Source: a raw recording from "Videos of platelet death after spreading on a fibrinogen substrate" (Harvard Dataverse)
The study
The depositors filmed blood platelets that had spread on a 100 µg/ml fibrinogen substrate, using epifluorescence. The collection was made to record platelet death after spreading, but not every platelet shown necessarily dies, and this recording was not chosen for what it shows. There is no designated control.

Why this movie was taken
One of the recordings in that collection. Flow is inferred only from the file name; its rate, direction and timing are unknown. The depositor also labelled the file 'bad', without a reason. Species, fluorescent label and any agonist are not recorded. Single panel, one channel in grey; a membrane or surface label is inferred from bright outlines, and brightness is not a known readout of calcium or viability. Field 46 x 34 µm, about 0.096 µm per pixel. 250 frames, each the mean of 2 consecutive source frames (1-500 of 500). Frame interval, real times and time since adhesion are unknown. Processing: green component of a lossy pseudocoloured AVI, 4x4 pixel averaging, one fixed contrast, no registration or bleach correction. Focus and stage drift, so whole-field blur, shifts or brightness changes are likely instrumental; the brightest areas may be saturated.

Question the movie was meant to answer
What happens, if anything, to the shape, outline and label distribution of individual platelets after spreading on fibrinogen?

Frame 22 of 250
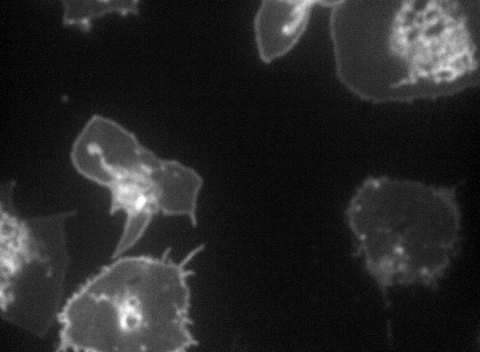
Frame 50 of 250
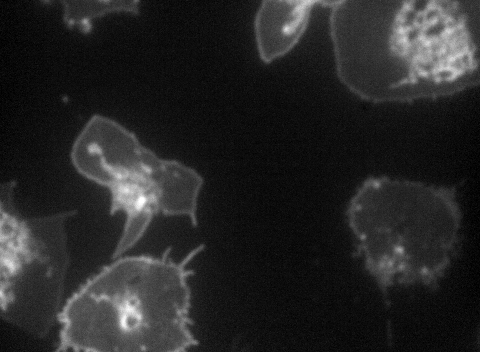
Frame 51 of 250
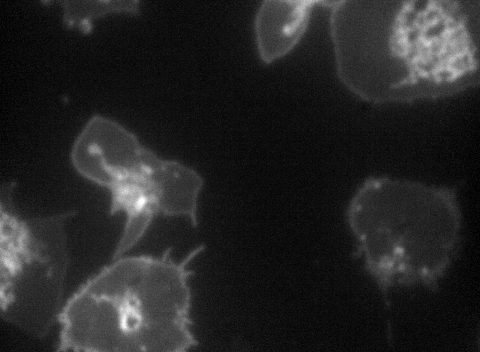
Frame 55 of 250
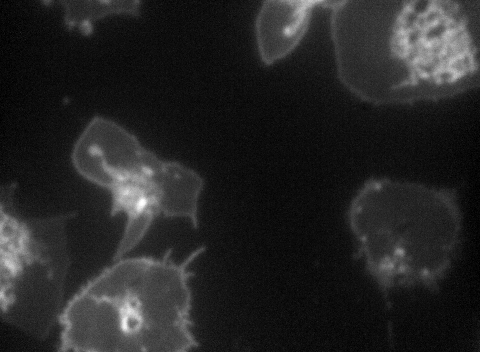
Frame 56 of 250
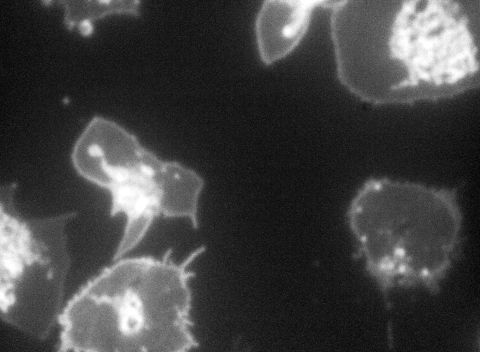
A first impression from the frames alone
A marginal bead becomes a ring-like body whose tip advances more than 1 µm without detaching. The frames show stepwise and slow outward movement, with the neighbouring margin still and neighbouring cells lacking such a body. Its form varies between round, tapered and angular, partly with focus. Late on its inner end also begins to move outward. Inference: a bleb being drawn off on a neck, an early procoagulant vesicle, or an adherent fragment pulled by fluid. Inner-end movement suits being pulled or pushed more than filling alone.

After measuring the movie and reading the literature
Bead on platelet edge enlarges outward, stays attached
In one of about seven platelets in view, a small bright bead on the cell edge became a larger, hollow-looking body whose outer end moved at least 1 µm outward while its base stayed nearly put until late; why it did so is untested.

What cannot be tested comes first: no annexin V, calcium or actin marker, no z information and no time base exist, so the nature of this body and any link to platelet death stay open.

What is seen is one event on one of about seven platelets or clusters in view. A bead on the lower edge of the upper-left platelet becomes a larger, weakly ring-like body. Aligned to the adjacent margin, its outer end advances 1.4 µm. Illumination or display breaks at frames 51 and 56 fall within the fastest part, but leaving out that interval still gives 1.07 µm, and 1.05 µm when every frame is blurred further. The base moves under 1 px until frame 200 and about 2 px later. It stays in contact to the last frame. The first reader's observation therefore holds, including the late movement of the inner end.

The first reader favoured pulling or pushing over filling alone. The evidence is mixed. By frame 50 the body has gained 1.4-1.6 times its label whichever of four lamellae is the reference, while a clump in another cell does not change in raw counts (0.99). Material was therefore added early. After frame 57 the gain is 1.0 to 1.65 depending on reference, and 1.07 in raw counts, so later lengthening could be growth or stretching of a fixed amount.

The early gain comes in two rises. At frame 11 a faint curved strand runs from the bead into the fluid; in the next frame it has gone and the bead is larger. Label in a wider box rises too, so this is not mere refocusing of nearby material. The rise at frames 45-50 has no visible arrival; it spans a focus dip at frame 46, and two nearby bodies change at the same time, which points to a shared disturbance. Strand capture or recoil is therefore a serious rival (35%) to a marginal bleb (45%).

Averaging two source frames and 4x4 pixels, lossy coding and display changes could exaggerate abruptness, outline and late brightness, but would not produce over 1 µm of advance against a registered margin. The field edge crops this platelet, so its body and the origin of the top-edge bodies are unseen.

No comparable event was found in 2 of 2 other long movies, a weak negative. The nearest opened paper describes platelet ballooning on fibrinogen with agonist or plasma (PMC5459805); tethers under flow are known on vWF and fibrin (PMC13385270). The record describes neither. This is a single new case of a known kind, in a recording labelled bad.

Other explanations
1. Capture or recoil of a membrane strand or fragment (about 35%). For: strand at frame 11 joined to the bead, then a lasting gain; a larger surrounding box also gains about 4k counts, so the label was not merely refocused from nearby; transient bead at frames 22-40; drifting objects. Against: strand seen once; no arrival seen at frames 45-50; does not itself explain the slow advance after frame 60.
2. Drawing-out by fluid force as the main cause (about 14%). For: after frame 57 the body lengthens while raw label is nearly constant (x1.07); base moves late; passing objects moved in the same +y direction. Against: label clearly rose before frame 50; flow direction and rate unrecorded; base stayed put for most of the advance. It may act on a body made by bleb or capture.
3. Drift, focus or display artefact for the whole advance (about 3%). Against: a check. It remains a possible source of the 3.1 px and the x1.35-1.49 label jump across the breaks.
4. Lifted or folded lamella flap (about 3%): not excluded, no z data.

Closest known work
Nearest opened: PMC5459805 (passages read). Platelet membrane ballooning and microvesiculation, including on fibrinogen in plasma or with thrombin, ADP or U46619; washed platelets on fibrinogen alone did not balloon. Same: membrane outgrowth from fibrinogen-adherent platelets. Differs: calcium and annexin V markers, platelet balloons in aggregates; here one marginal body, no markers, agonist unknown. Its reference list includes Heemskerk 1997, titled as finding bleb formation on collagen but not fibrinogen; not opened.
PMC13385270 (passages read): integrin-rich tethers from platelets under flow on vWF or fibrin, some transient and retracting; nearly undetectable on fibrinogen. Same: possible strand and recoil. Differs: resting platelets, 1000 per second shear, no bleb.
PMC6012506: abstract only; aquaporin-1, ballooning and microvesiculation on collagen.
Left as new: only the single-event time course, with a strand seen at one of the abrupt gains.

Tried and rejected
Drift and focus as the whole cause: rejected by registration, added blur and sharp-frame checks. An earlier registration was biased at frames 22-40 by a transient bead on the reference margin; a check removes it. Lamella-threshold tip failed late as the lamella dimmed, and the first inner edge was contaminated. Phase correlation on dim patches locked on fixed pattern and was not used. Threefold label gain and continued late filling withdrawn after four-reference normalisation. Searches on tethers, flow and phosphatidylserine gave no closer match.

